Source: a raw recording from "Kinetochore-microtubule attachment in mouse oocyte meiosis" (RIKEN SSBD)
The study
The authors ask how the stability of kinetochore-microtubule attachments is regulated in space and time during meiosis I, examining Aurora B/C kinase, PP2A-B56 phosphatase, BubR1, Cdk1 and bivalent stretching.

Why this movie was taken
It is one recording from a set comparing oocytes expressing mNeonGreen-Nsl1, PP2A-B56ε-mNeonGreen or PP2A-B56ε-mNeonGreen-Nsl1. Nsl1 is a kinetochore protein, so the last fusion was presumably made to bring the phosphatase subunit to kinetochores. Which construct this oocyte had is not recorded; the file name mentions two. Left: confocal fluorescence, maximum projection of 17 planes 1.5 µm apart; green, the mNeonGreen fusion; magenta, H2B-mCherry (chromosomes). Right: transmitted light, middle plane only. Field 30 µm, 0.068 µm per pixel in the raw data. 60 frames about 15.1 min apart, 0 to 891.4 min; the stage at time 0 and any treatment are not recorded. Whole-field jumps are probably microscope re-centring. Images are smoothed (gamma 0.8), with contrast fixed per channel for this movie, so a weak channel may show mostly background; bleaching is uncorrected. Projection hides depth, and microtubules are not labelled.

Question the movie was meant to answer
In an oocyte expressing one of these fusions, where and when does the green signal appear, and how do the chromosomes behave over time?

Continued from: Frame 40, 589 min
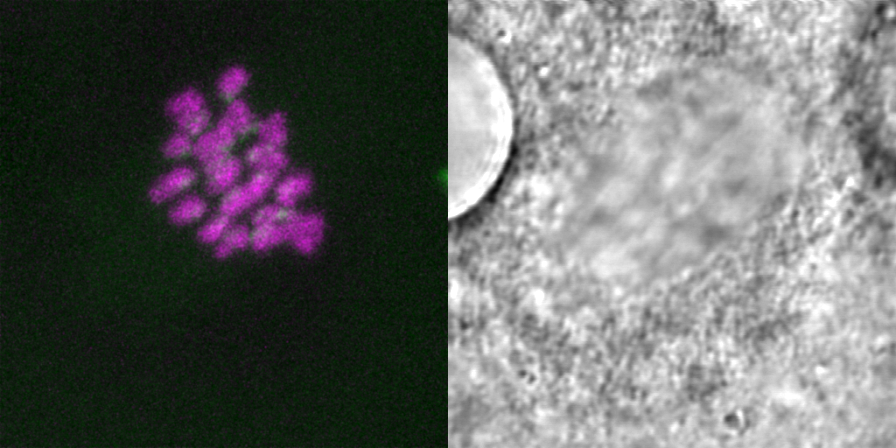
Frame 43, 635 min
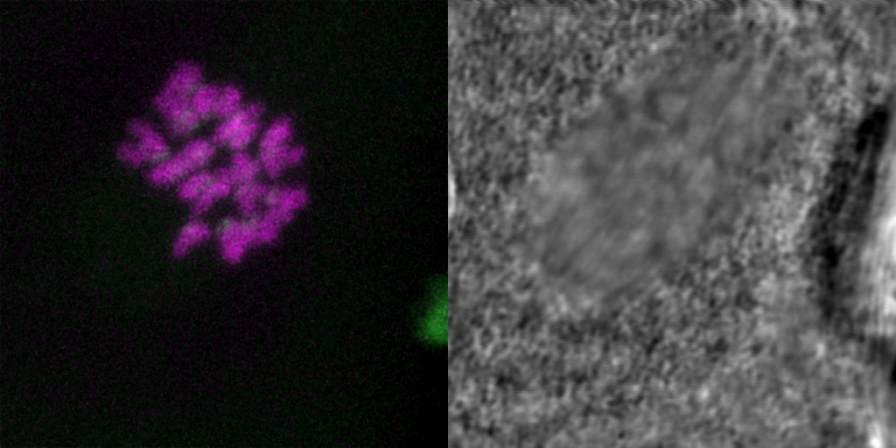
The meiosis II spindle is maturing, but the dyads still do not hold a tight plate, so the oocyte remains in late prometaphase II. The organelle-poor spindle body has changed from a mottled oval about 19 µm long to a clearly streaked one of about 24 µm, probably as microtubules bundle along its axis, though tilt may contribute. Dyads stay parallel to the streaks, in a ragged band about 13–15 µm long and 9–12 µm across.

One chromosome body stood clear of the band toward one pole at 619 min and was back at its edge by 635 min. Its mNeonGreen focus lay at the end facing the band, so its kinetochore was not leading it poleward; the arms more likely were pushed out, and kinetochore attachment may have drawn it back. Overlap hides the dyad's path.

About 25–35 kinetochore foci remain on the dyads, over a weaker signal along the arms. The mNeonGreen midbody has re-entered view beside a cleft that is probably the oocyte–polar body boundary, so this remnant persists about four hours after anaphase I. The construct remains unresolved. The 589 min background rise vanished together with the brighter transmitted light, supporting an optical cause.

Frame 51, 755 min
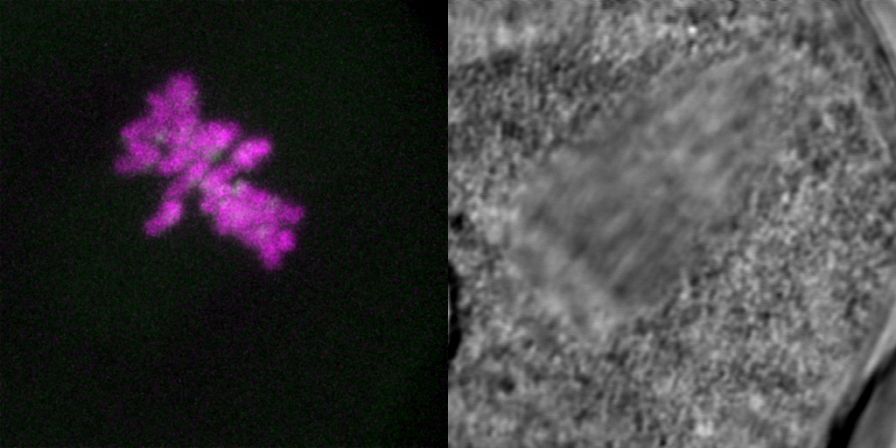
The oocyte brings its dyads to a meiosis II metaphase plate but cannot hold it firmly. By 680 min the 9–11 µm wide band had tightened to about 5–6 µm, centred on the streaked spindle. At 695 min it split into two clusters, and by 710 min dyads stood off toward both poles. Most had rejoined by 740 min, so this was failing alignment rather than anaphase II. Kinetochore attachments are probably being lost and remade, though tilt may exaggerate the tight stage.

At 755 min the band is about 14 µm long and pinched in the middle. Rods have projected there on opposite sides since 710 min, their outer ends about 7–8 µm apart. Their mNeonGreen foci lie toward the band rather than at the outer tips, so the arms point poleward and the kinetochores do not lead. They are therefore more likely dyads pushed off-centre than separated sisters, whose kinetochores should face the poles.

The spindle stays 21–24 µm long, and no segregation fits the metaphase II arrest that Emi2 normally imposes by restraining APC/C.

The mNeonGreen midbody was last seen at 650 min, leaving view as the cell boundary moved. About 30 kinetochore foci persist within the band, over a diffuse signal along the arms, and still do not identify the fusion.

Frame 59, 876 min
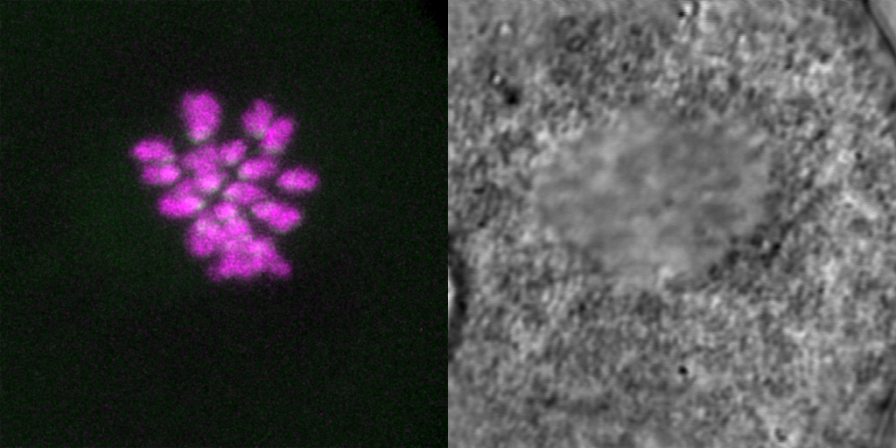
The oocyte is still holding its dyads in meiosis II, and its spindle has probably turned so that we look obliquely toward one pole. By 801 min the dyads had regrouped into parallel rods in a band about 6–7 µm wide. They spread from 816 min, and by 876 min they formed a rosette about 12 by 13 µm, the outer dyads fanned around the centre. Meanwhile the streaked spindle body stayed roughly 25 µm long until 831 min, then appeared as an unstreaked oval about 15 by 11 µm, as expected when bundles point toward the viewer. Genuine spindle shortening could contribute.

Distinct mNeonGreen foci lie at the inward ends of most outer dyads, and others fill the centre, about 40 in all, as expected if the two sister kinetochores of 20 dyads are becoming separately visible. Mouse centromeres are near chromosome ends, so this supports kinetochores facing the spindle axis and arms pushed outward. A diffuse signal along the arms has also kept growing. Neither pool identifies the fusion.

The single array shows no anaphase II, consistent with continued arrest.

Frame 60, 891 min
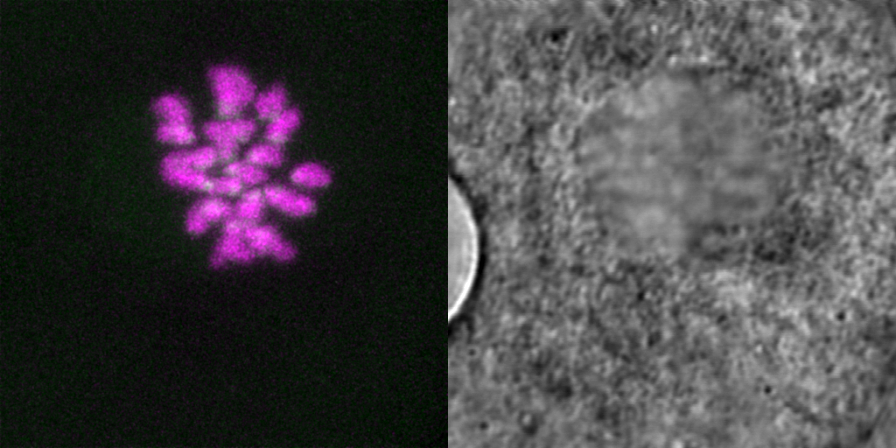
The oocyte is still holding its dyads in meiosis II as the recording ends, with no separation into two sets and no nucleus re-forming. The rosette barely changed, at about 12 by 13 µm, and most dyads kept their neighbours, although a pair on one flank swung round. The organelle-poor spindle zone became rounder, about 14 by 13 µm instead of 15 by 11 µm. This supports a nearly pole-on view, although some spindle shortening remains possible. Dyads around the rim still mostly point outward, probably with arms pushed away from the spindle axis while kinetochores are held nearer it.

Clear mNeonGreen foci persist at the inward ends of the outer dyads, including the largest, with others in the centre. Overall, the fusion built up at nearly all kinetochores through prometaphase I, left them for the central spindle and midbody at anaphase I, and returned to them in meiosis II. The central-spindle phase favours a fusion containing B56ε over Nsl1 alone. Whether it was tethered to Nsl1 stays open: losing kinetochore signal at anaphase suits the untethered form, but a sibling whose file name lists only Nsl1 fusions behaves the same way.

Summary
This mouse oocyte completed meiosis I and stayed in meiosis II. Its nucleus began to leak by 15 min, and envelope and nucleolus were lost by 30 min, probably through Cdk1 activation, as its chromatin collapsed into one mass. From 45 to 91 min, condensed bivalents spread apart, probably pushed by microtubules growing among them. They were then reshuffled (106–166 min), and more of them came to share one axis (181–212 min), with fusion-marked kinetochores at opposite ends, as expected when homologues bi-orient and errors are corrected. By 287 min they formed a loose equatorial band, but never a tight plate. Homologues separated between 363 and 378 min, probably when separase cut arm cohesin, and by 393 min an indentation suggested polar body cytokinesis. The retained dyads stayed condensed, spread by 468 min, and were drawn into a band on a new spindle by 589 min. This band tightened by 680 min, then loosened repeatedly. At 891 min the dyads formed a rosette, probably a near pole-on view, with no anaphase II.

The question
The movie answers this well for where and when, but not for which construct. The mNeonGreen fusion was kept out of the nucleus at 0 min and entered it by 15 min. Faint kinetochore foci appeared at 60–76 min and rose from about 12 to 38 by 151 min and about 42 by 212 min, near the 40 expected. They stayed to 378 min, while a weaker signal grew along chromosome arms. At 393 min the fusion was strong between the separating chromosomes, probably on the central spindle, then narrowed to a midbody-like structure seen intermittently until about 650 min. Kinetochore foci nearly vanished at 408–438 min, returned from 453 min and persisted to 891 min. The chromosomes congressed loosely, segregated at 378–393 min and remained in meiosis II. The central-spindle signal favours a fusion containing B56ε; whether it was tethered is unresolved, because a sibling whose file name lists only Nsl1 fusions behaves alike. Without known controls or labelled microtubules, the movie cannot show whether the fusion changed attachment stability.

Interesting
1. Kinetochore signal built up over about two hours of prometaphase, and by 212 min all clearly isolated elongated bivalents had foci at both ends, before congression. Gradual PP2A-B56 recruitment is known in mouse oocytes (PMC7072534), but accumulating fusion protein could also explain the rise. Confidence: high for the pattern, low for the cause. Test: compare with an Nsl1-only oocyte at matched expression, and with a BubR1 mutant that cannot bind B56.

2. Within about 15–30 min of anaphase the fusion left kinetochores for the central spindle, and it returned to kinetochores in meiosis II. Falling and rising Cdk1 activity may switch PP2A-B56 between BubR1 and central-spindle partners such as KIF4A (PMC12357305). Confidence: high for the switch, moderate for the partner. Test: co-image tubulin and KIF4A, use a binding-deficient B56ε, and inhibit Cdk1 acutely.

3. The meiosis II band tightened at 680 min, split at 695–710 min and regrouped by 801 min, without anaphase. Kinetochore foci on projecting dyads faced the band, so arms rather than kinetochores probably led outward; spindle tilt may contribute. Confidence: low to moderate. Test: track kinetochores and spindle poles in 3D, with and without Aurora B/C inhibition.

